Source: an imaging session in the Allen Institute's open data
# When a whole patch of motor cortex moves the spout

Brain–computer interface experiments in mice often ask one neuron to do the work. In this session the job fell to the average brightness of 239 cell outlines in the upper layers of motor cortex. What mattered was therefore whatever the cells had in common.

What they had in common was a simple cycle. The patch brightened as the mouse set out to get water, stayed bright until the water came, and then fell below its usual level while the mouse drank. This cycle happened to suit the task, which demands activity followed by quiet. But an average over hundreds of cells moves by only a few percent, and so it is vulnerable to anything else that changes the whole field. A slow brightening first helped the spout along, and then brought the task to a halt.

## The tissue and the task

The mouse was a head-fixed, ten-month-old female whose excitatory neurons expressed the calcium indicator jGCaMP8s. A two-photon microscope imaged a patch of primary motor cortex about 0.6 mm across and 125 µm deep, roughly the top of layer 2/3, 19 times a second. Each outline collects light from a cell body and from the neuropil, the mesh of axons and dendrites around it. "Cell" below means this mixture, and several pairs of outlines overlapped. The 235 outlines that stayed in view make up "the field".

Each trial began with a water spout withdrawing and a go cue. Fluorescence above a threshold then stepped the spout back towards the mouth. If it covered 6 mm within ten seconds, a lick released water. After a reward, the next trial could not begin until fluorescence had stayed below threshold for half a second.

There were two blocks, about four minutes apart. In the first, the spout arrived on 16 of 20 trials, but only 7 were rewarded, because few licks registered. Even rewards usually drew just one recorded lick, so the sensor was probably missing most of them. In the second block the spout arrived on all 43 trials and 41 were rewarded. The mouse's earlier training is unknown.

In the published single-neuron version of this task, mice improve over tens of trials, and the controlling neuron gains more activity than most of its neighbours (Daie and colleagues, bioRxiv 2026, PMC12991118). Mice can also learn over days to control the bulk calcium signal of a cortical region (eLife 2026, PMC13609482). This session lies between those scales. Unless a source is given, the numbers below come from this one mouse. Percentages are changes in fluorescence relative to its resting or average brightness, with slow drift removed until the drift itself is the subject.

## The field acts as one, probably through its neuropil

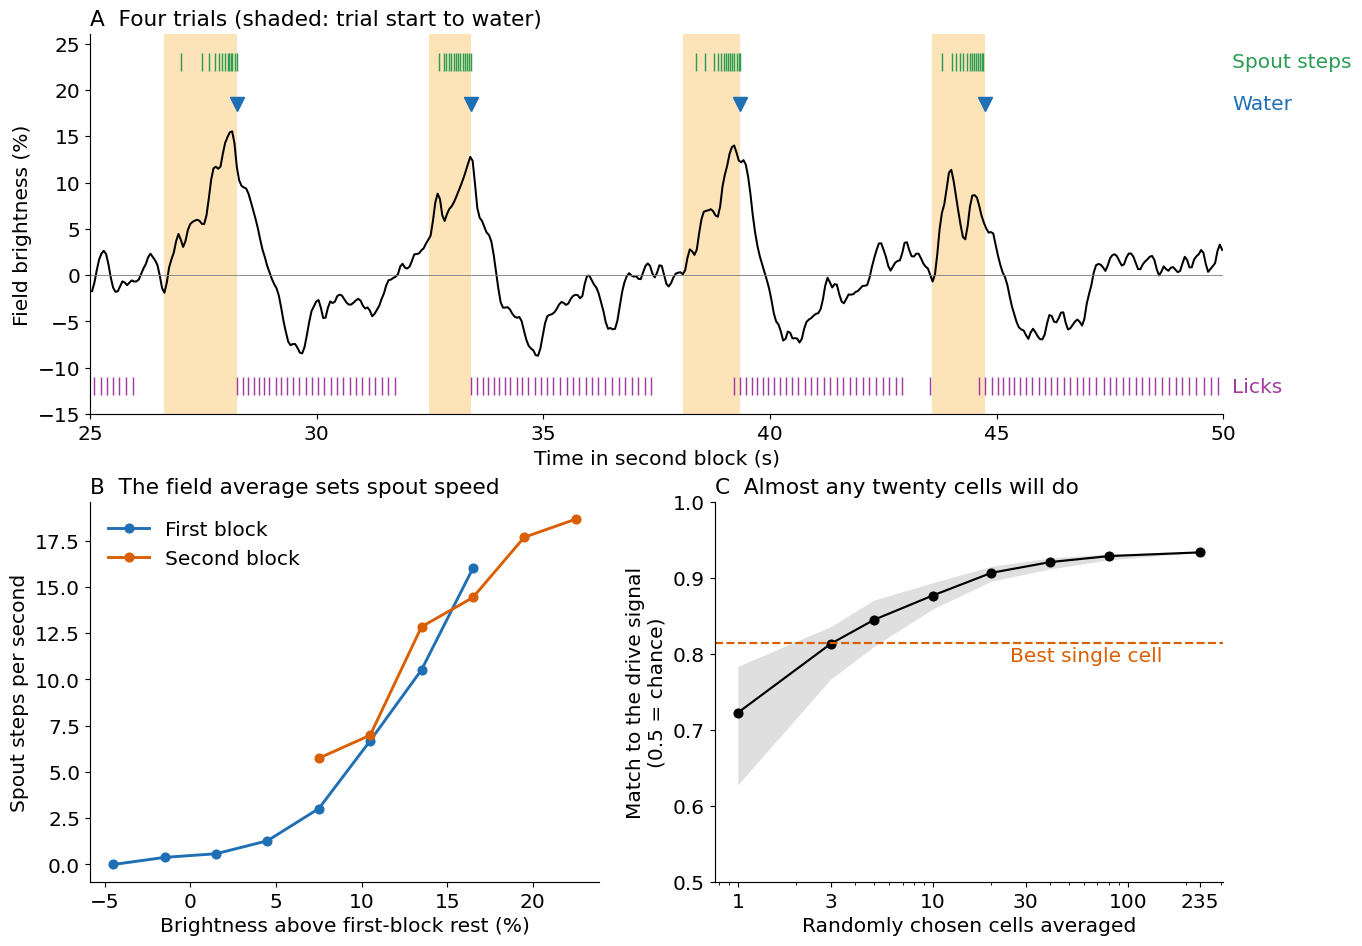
The session is labelled as single-neuron conditioning, but the rig's settings list every outline as selected, without saying how each was weighted. The spout behaved accordingly. Its speed followed the field average with a delay of about 0.3 seconds. It barely moved at resting brightness and took about 15 steps a second when the field was 16% brighter. About 11 steps brought it to the mouth.

The field average matched the rig's above-threshold signal with a score of 0.93, where 0.5 is chance and 1 is perfect (0.85 to 0.90 in stretches with little drift). A typical cell scored 0.72 and the best 0.81. Three random cells together typically did as well as the best one, and twenty reached 0.91. Without its twenty best cells, the field still scored 0.93. Behaviour was equally easy to read. On held-out trials, one random cell told the spout's final approach from drinking 83% of the time, and ten cells did so 98% of the time.

This does not mean that every neuron fired on every trial. Large calcium transients belonging to a single cell, the rises of roughly 35% or more that stand clear of the noise, were scarce. In about 14 minutes, only 32 of the 235 cells had three or more, and 142 had none. Yet those 142 brightened by 6.2% at the start of second-block trials, not far short of the 7.9% in the most active cells. When the microscope's tracking abruptly shifted all the outlines by about 8 µm, a typical cell changed by 9%, but the field average changed by only about 1%.

The spout was therefore probably driven in large part by neuropil, which is known to carry the activity of the surrounding network into signals from cell bodies (Neurophotonics 2019, PMC6664352). Small, unresolved firing in many cells could contribute too. At this shallow depth, the neuropil includes dendrites of deeper neurons and axons from other areas, so some of the controlling activity may not belong to the outlined cells at all.

## A flash at trial start becomes a plateau

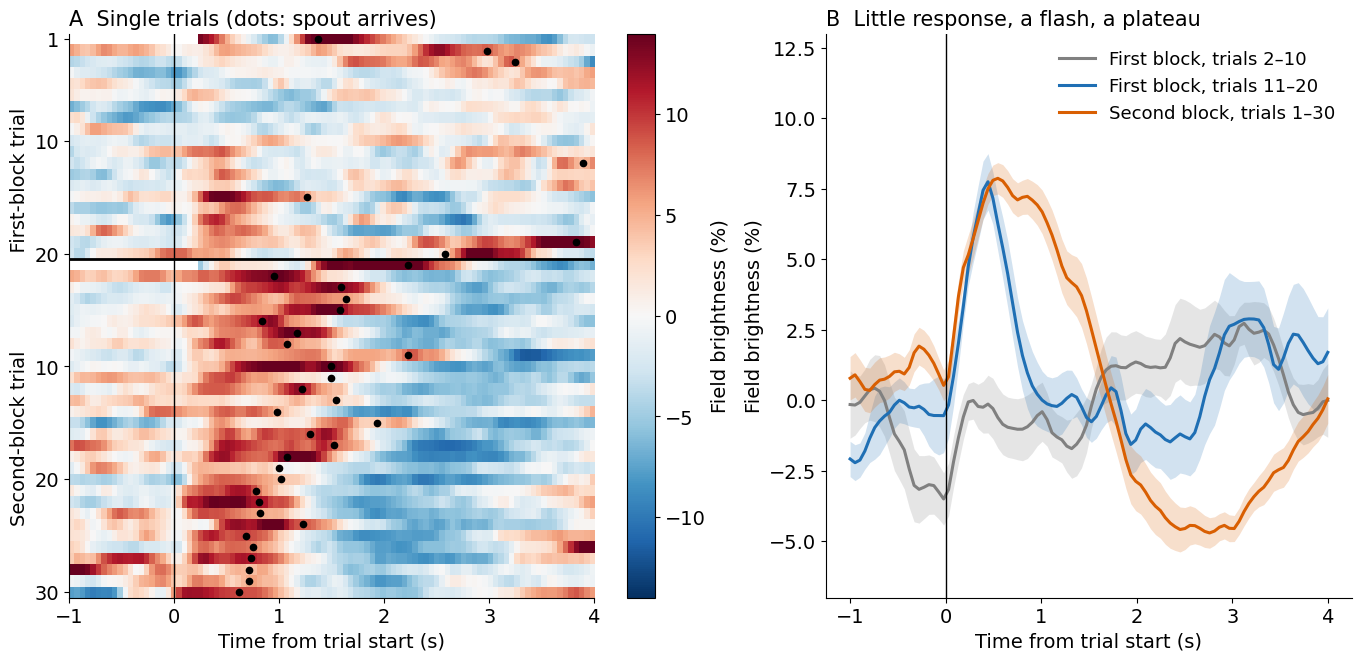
Early in the first block, the field responded weakly to a new trial. On trials 2 to 10 it climbed out of a brief dip of about 2.5%, reaching only 1.1% above the preceding second at around 0.4 seconds after the start. On trials 11 to 20 it rose on every trial, by 6.6% on average. This response was a flash. By about 0.9 seconds only 2.1% remained, and the spout usually stopped short until a later surge came along.

In the second block the initial rise was no larger, at 5.7%, but it lasted. At 0.9 seconds the field was still 6.1% up (p = 0.01 against the earlier flash). The response was evident within about 0.15 seconds of the command to withdraw the spout, and it appeared on 27 of 29 measurable trials among the first thirty. None of a thousand time-shifted versions of the recording produced a rise as large.

Duration made much of the difference to the task. The median time to bring the spout in fell from 4.9 seconds in the first block, counting failures at the time limit, to 1.5 seconds over the first ten trials of the second. Resting fluorescence was also 2.5% higher in the second block, which helped. But first-block activity raised by that amount would still have needed about 3.8 seconds.

The plateau had no fixed length. The field dropped back through its average level about 0.45 seconds after the water, whenever the water came (correlation 0.94). Some of this link is built in, because the plateau is what brings the spout. But when the same rule is applied to surges between trials, their endings follow the imaginary arrival far more loosely (correlation 0.44). Water came within 0.15 seconds of the spout, so either could have been the signal to stop.

One plausible mechanism is a loop through the outside world. The withdrawing spout triggers a flash, the flash starts the spout moving, and the sound and feel of its approach keep an expectant mouse active until it can drink. Whether the change between blocks was learning is open. The plateau was already there by the second trial after the pause. The flash first appeared just after the spout had arrived without yielding water, and just as the brain settled about 9 µm from its earlier position, which hints at a change of posture. Changes in attention, posture or spout position could explain either. The session has no trials in which the spout moved independently of the brain, which would be needed to test the loop.

## Drinking dims the field

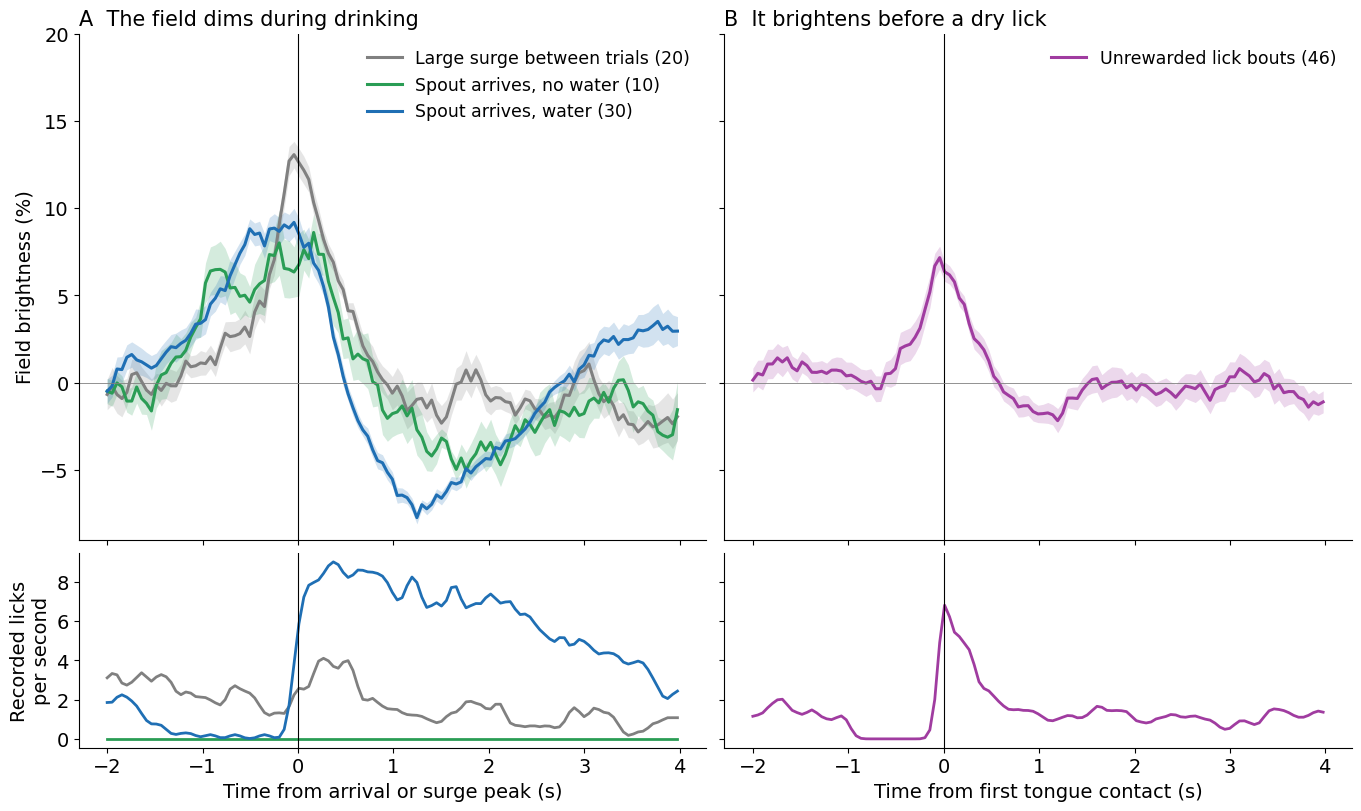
Motor cortex might be expected to be busiest while the tongue is busiest. This patch did the opposite. It peaked about 9% above its average level just before the rewarded lick, and reached a trough 7.5% below average 1.2 seconds later. Between one and two seconds after the spout arrived, while the mouse licked seven times a second, the field was 6.0% below average, and about 4% below its level during lick-free waiting. It dipped on all of the first thirty trials of the second block and recovered by about 2.7 seconds.

Once sideways tissue movement was allowed for, 224 of the 235 cells dimmed reliably and at most one or two brightened. There was no visible group of drinking cells, although the shared signal could conceal weak ones.

Licking alone does not explain the dip. Licks made three to five seconds after the water came with the field 2.4% above average.

Nor is the dip an automatic rebound from activity. Twenty surges between trials, with the same total size as those that brought the spout in, were followed by a fall of only 0.7%. Water is not the whole explanation either. On ten first-block trials the spout arrived and no water followed promptly, and the field still dipped by 3.4%. That is shallower than the 6.0% on that block's six promptly rewarded trials (p = 0.03), but deeper than after its spontaneous surges (p = 0.02). The mouse may well have been licking undetected on those dry trials. The dip seems to mark the end of the approach, with water deepening it.

The brain did move around the time of reward, and the tracking often reported a jump of about 8 µm in depth as well as sideways. However, the dip remained 5.9% after allowing for sideways movement, and was 6.4% on the 13 trials with no large tracking jump during it. Blood is a harder rival to dismiss, since changes in vessels can produce two-photon signals comparable to those of activity indicators (eLife 2025, PMC12119086). One observation favours a real quietening. Fast shared fluctuations were about a third smaller in the dip than two seconds later, far more than a 6% shadow would cause. Large single-cell transients do not settle the matter. They began at about 0.2 per second across the field during the dip, against 0.8 just before water, but were about as rare once the field had recovered.

My guess is that this patch is concerned with the limb and postural movements of getting ready, and loses its drive when the mouse settles to drink. Active inhibition would look the same.

## The field surges before a lick, with little warning

While waiting between trials, the mouse began 46 bouts of licking at the dry spout. These show what the circuit does when nothing announces an action. The field reached half its rise 0.2 seconds before the tongue made contact, peaked about 7% up just before contact, and subsided within about half a second. A rise preceded 35 of the 46 bouts.

There was no long build-up in the field average. In the last 0.3 seconds before contact, it distinguished a coming bout from lick-free waiting with a score of 0.82. One cell scored 0.67 and ten scored 0.78. Between 0.6 and 1 second before contact, even the whole field was at chance, at 0.52.

The tissue itself began to shift at nearly the same moment, only about one imaging frame behind the fluorescence. The body was presumably already moving before the tongue landed. The surge is thus better read as part of launching a movement than as advance planning. Movement-related activity is widespread in the mouse brain (Nature Neuroscience 2025, PMC12779545), so it need not be a command to the tongue.

## Surges between trials mostly come with licks

The field produced about 13 sizeable surges a minute while waiting in the second block. Of 59 such surges, 78% fell within half a second of a lick, compared with about half of arbitrary waiting moments at the same stage of the block. Eight surges go against a pure movement account. They were just as large, with no recorded lick nearby and no comparable tissue shift.

The cells that brightened most before dry licks also tended to brighten most at trial start. The two patterns correlated at 0.80, but much of that came from the tissue sliding under the outlines in the same way on both occasions. Allowing for movement left a correlation of about 0.3 to 0.5, depending on how strictly it was done. In the strictest case the pattern of dimming during drinking matched just as well, so the likeness may simply reflect how much neuropil each outline contains.

My guess is that the mouse drew on a state it already had. The patch brightened when the animal launched an action, and success may have come from producing that state at trial start and holding it for a second. These signals are too mixed to show whether the same neurons fired on both occasions.

## A slow brightening speeds the trials, then jams the task

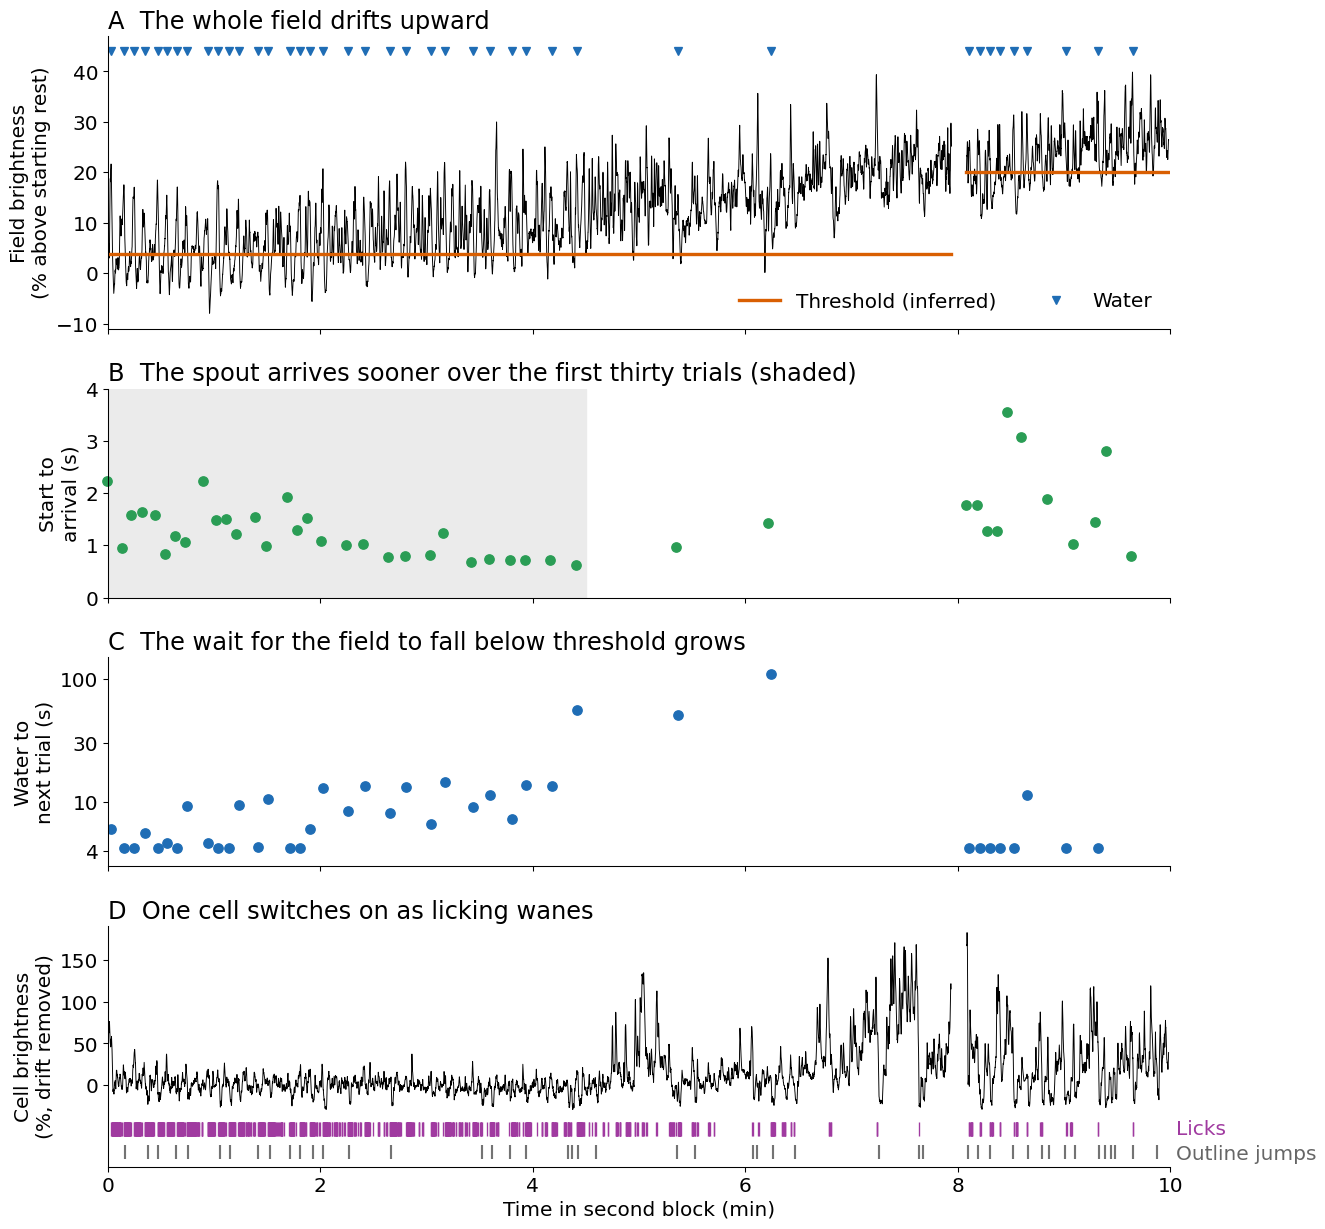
Across the first thirty trials of the second block, the spout's journey shortened from a median of 1.53 seconds in the first ten to 0.74 in the last ten. This looks like a learning curve. Yet the field's response to trial start did not reliably grow: it was 5.7%, 4.9% and 6.6% in successive sets of ten trials.

The level beneath the response, however, was rising. Resting fluorescence climbed by about 4% over those trials, and by 22% over the whole ten-minute block. Passing the recorded activity through the measured relation between brightness and spout speed gives journeys that shorten from 1.39 to 0.92 seconds. With the drift taken out, they go from 1.41 to 1.23 seconds, with no reliable trend across trials. Drift thus accounts for about 0.3 of the 0.8 seconds gained. The reconstruction captures only about 60% of the real speed-up, and the rest could include true improvement.

The same drift kept the field from staying below threshold. The wait from water to the next trial grew from about 4 seconds to about 12, and then to 56, 51 and 110 seconds. Even as its trials got faster, the mouse went from a reward every 6.6 seconds to one every 12. Trials resumed after a short break in imaging, when the effective threshold stepped up by about 15%. The experimenter presumably intervened, although the saved settings show no change.

The brightening was probably not more firing. Even the floor of the drinking dip rose by about 22%. All 235 cells took part, roughly in proportion to their starting brightness, and the middle half rose by 17% to 26%. The focal plane moved only a few micrometres, and the first block showed no such rise. A change in the light path or in blood volume would fit, although a slow, widespread change in calcium cannot be excluded. Whatever its source, the interface treated it as neural effort.

## One cell wakes as the task stalls

Against this uniform background, one cell, seen through two overlapping outlines, went its own way. During the first four and a half minutes of the second block, it was more than 30% above its usual level for only about 1% of the time. Afterwards it was above that level 35% of the time, and 64% during the deepest part of the stall. Its bursts rose to more than twice its earlier brightness, even with the drift removed. It was also bright in the opening seconds of both blocks.

Its awakening coincided with a fall in recorded licking from 3.6 to 0.6 contacts a second. It contributed almost nothing to the field's drift. It appeared to dim after water, but on ten of eleven late rewards the tracking also jumped, probably carrying the outlines off the cell. Fifteen jumps without water dimmed it at least as much, so its response to water is unknown.

The rest of the field had changed by then as well. In the final trials the start response was down to 3.3%, and a reward drew a median of 4 recorded licks in three seconds, against 22 earlier. The tissue moved about half as much when the cell was active as when it was quiet, so the cell may favour a still, disengaged state that takes over when the mouse is idle or sated. That is a guess about one cell, singled out because it was conspicuous. There was no video, and the lick sensor may have been missing contacts.

## What this session adds

In this mouse, the activity shared across a superficial patch of motor cortex followed the beginning and end of an approach to water more closely than it followed licking. It rose as an action was launched, could persist until the goal arrived, and fell below average during drinking. That was enough to run an interface without relying on any particular neuron. It also shows what averaging costs: the distinctive activity of single cells all but vanishes, while a slow change common to all of them can take control.

